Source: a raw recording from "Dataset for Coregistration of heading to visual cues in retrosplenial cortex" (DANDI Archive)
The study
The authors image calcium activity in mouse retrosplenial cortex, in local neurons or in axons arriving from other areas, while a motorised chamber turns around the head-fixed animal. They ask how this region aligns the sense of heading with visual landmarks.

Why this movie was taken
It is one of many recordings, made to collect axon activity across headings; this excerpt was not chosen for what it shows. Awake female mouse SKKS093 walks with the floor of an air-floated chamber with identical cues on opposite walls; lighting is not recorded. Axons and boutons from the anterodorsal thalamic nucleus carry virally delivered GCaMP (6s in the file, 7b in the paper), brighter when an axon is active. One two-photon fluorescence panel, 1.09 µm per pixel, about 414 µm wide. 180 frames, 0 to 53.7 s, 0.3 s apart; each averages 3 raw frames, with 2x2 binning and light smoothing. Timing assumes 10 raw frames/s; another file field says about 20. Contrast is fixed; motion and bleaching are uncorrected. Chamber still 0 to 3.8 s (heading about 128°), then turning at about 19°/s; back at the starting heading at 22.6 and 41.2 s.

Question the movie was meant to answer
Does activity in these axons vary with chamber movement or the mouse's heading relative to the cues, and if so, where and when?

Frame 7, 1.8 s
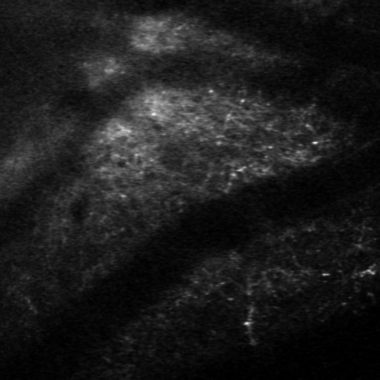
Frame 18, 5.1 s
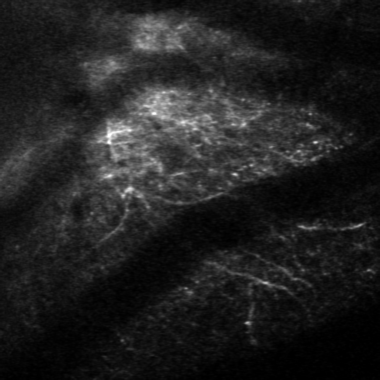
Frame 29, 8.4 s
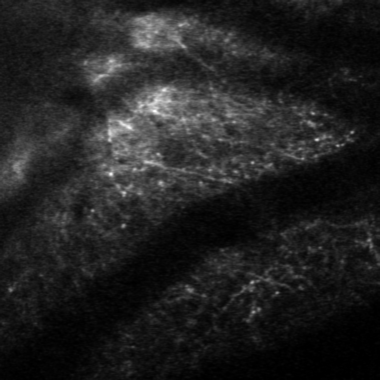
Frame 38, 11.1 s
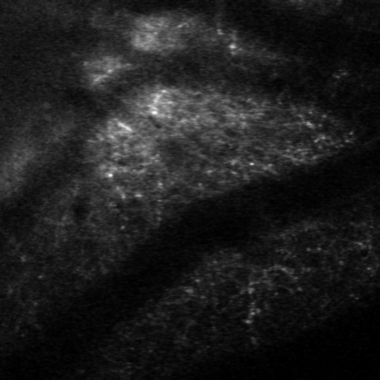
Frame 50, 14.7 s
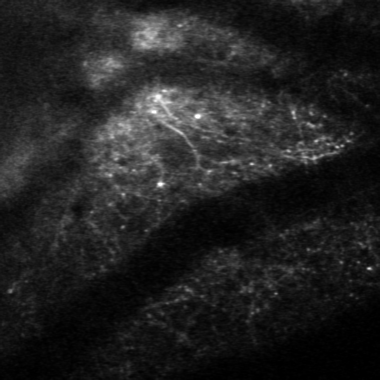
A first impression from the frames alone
A group of branches returns in the same order about 38 to 41 s later. Seen: the upright row is on from 1.2 s, the thick stretch and the bouton pair above the upper band from about 9 to 12 s, and the intense bouton with a faint lower-mesh shaft from 14.7 s. Late in the clip the row returns at 40.8 s, the thick stretch and apparently the same bouton pair at 50.4 to 50.7 s, and the bouton with the shaft at 52.8 s. The order is kept and the lags are similar. This link was not made in the notes. Inference, three readings: (a) two turns (37.2 s) plus a slow drift of internal heading; (b) if the file's alternative rate of about 20 raw frames/s is right, one turn lasts about 37 labelled seconds, so this is close to a one-turn return and many reported failures to return were never tested; (c) the focal plane drifted away and came back. Against a clean return, the forked arbor of 6.0 s and the curved branch of 14.7 s do not come back, and the shaft and bouton also fired in between. The early brightening at 4.5 to 5.1 s would also precede turning under (b).

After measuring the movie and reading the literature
Claimed 39-second replay does not exceed chance
Four bright axon pieces do reappear about 39 s after an earlier brightening, but three of the four also lit up in between, and across 300 bright spots the number returning at that delay (40) was about what chance gives (35).

Two things cannot be settled here, so they come first. Depth cannot be tested, because the file has no z-stack or structural channel. And one count went against my reading: slightly more spots than chance return at 37.5-39 s (p 0.01 and 0.05, uncorrected).

Thalamic heading axons are expected to light once per turn, about every 18.6 s. The first reader proposed that four structures returned together, in order, after 38-41 s.

The flashes are real: 4 of 4 have an early and a late appearance. But 3 of 4 also returned in between, at 20.7-31 s, with template matches of 0.82-0.95. The fourth, the row, bursts many times on each side of a near-silent gap. Two of the four overlap on the second pass, so the order is not clearly kept.

Across the field the grouping is not supported. The registered correlation matrix has no band at that lag. Lagged correlation over 300 spots is -0.04 at 39.5 s, and near zero at one and two turns. The same measure finds a one-turn return in another recording of this mouse and in cell bodies (2 of 5 other movies), so it can detect one. Counting events, 40 of 300 spots return at 39.5 s, against 34.8 expected, and 32 of those 40 also fire in the middle. The excess at 37.5 s is matched by excesses at 43.5 and 45 s, and the null ignores that spots share axons, so I treat it as weak.

The frame-rate alternative is closed. All six movies change within about a second of the labelled turn start. Turn starts are spaced by 1250 raw frames, which is 125 s at 10 Hz and agrees with the paper's cycle and stated rate. Two movies repeat at about 18 s.

A drifting compass would shift axons together; peak headings of three structures share no shift.

The start and end of the clip look alike partly because the middle differs. Texture outside bright branches switches near 15-18 s and back near 34-37 s. That could be a focal excursion, a known hazard for boutons, or a global activity change. Another movie showed partial synchrony with the same test, tiles were split 17 of 38, and short-term agreement between regions was modest, so I do not claim either.

The passages read in the paper describe averaged heading tuning, not a two-turn return. The claim covers this one 54 s clip. I conclude that the proposed return is a selective pairing of ordinary events. The practical point is that focus should be checked before this clip's missing returns are read as biology.

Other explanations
(a) A true two-turn return with internal heading drift: about 8%. For: event-count excess near 37.5-39 s (p 0.01 and 0.05, uncorrected). Against: no lagged correlation at 37.2 or 39.5 s; 32 of 40 returning spots also fire in between. Peak headings show no common shift: pair -80, +92, -71, -41 deg; thick stretch +127, -121, -122, -41; bouton -23, +138, -82, -22. Pair and thick stretch fired near one turn later (19.2 and about 18 s), so a loose one-turn heading preference in those two is possible; it rests on three passes of hand-picked spots.
(b) Frame-rate error making 37 labelled seconds one turn: about 1%. All 6 of 6 movies change position or brightness within about 1 s of the labelled turn start. Turn starts at raw frames near 2500, 3750, 5000, 6250 are multiples of 1250 = 125 s at 10 Hz, matching 90-120 s rotation plus 5 s rest at 10 Hz. The file name says 3 rpm = 18 deg/s. 580 and 596 repeat at about 18 s. The 4.5-5.1 s brightening therefore follows turn onset.
(c) Focus alone creating all the flashes: about 15%. Against: sharp onsets within 1-3 frames and repeated bursts look like calcium events.
Remaining about 6%: other causes. Bleaching was not measured separately. Saturation (0.02% of pixels) and lateral motion (under 2 px) do not explain it.

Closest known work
Nearest: PMC10082791 (passages opened), same dataset; ADN axons tuned to heading, so returning once per turn. Differs: no two-turn sequence; nothing new is left once the grouping fails against chance.
PMC7318612 (passages opened): z-motion in awake mice makes boutons appear or disappear. Same hazard; differs in measuring depth with a vessel dye and reference volume, which this file lacks.
PMC10060160 (passages opened): the ADN head-direction population drifts and resets as one rotating representation. Differs: not ADN axons imaged in retrosplenial cortex of head-fixed mice; a coherent drift would predict a diagonal band, not seen here.
PMC10932540 (abstract only): ADN and RSC heading signals nearly synchronous.

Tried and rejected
Raw lag curve: bump at 39 s (0.05), larger at 46-47 s (0.09), both on the broad early/late block, gone after detrending. Rank order of peaks: weak even in controls, so its null counts for little. Tile likeness: 17 of 38, no majority. First principal component by quadrant: synchronous in 582 (0.77-0.94) but also in 576 and partly elsewhere, not specific. Large-scale brightness ratios as a depth gauge: dominated by activity. Could the excerpt or processing make it? Averaging 3 frames, 2x2 binning and smoothing cannot create a 39 s lag. The short excerpt (2.7 turns) can: only events of the first 15 s can be paired at that lag, which favours chance matches. Imaging a single plane leaves depth change unmeasured.

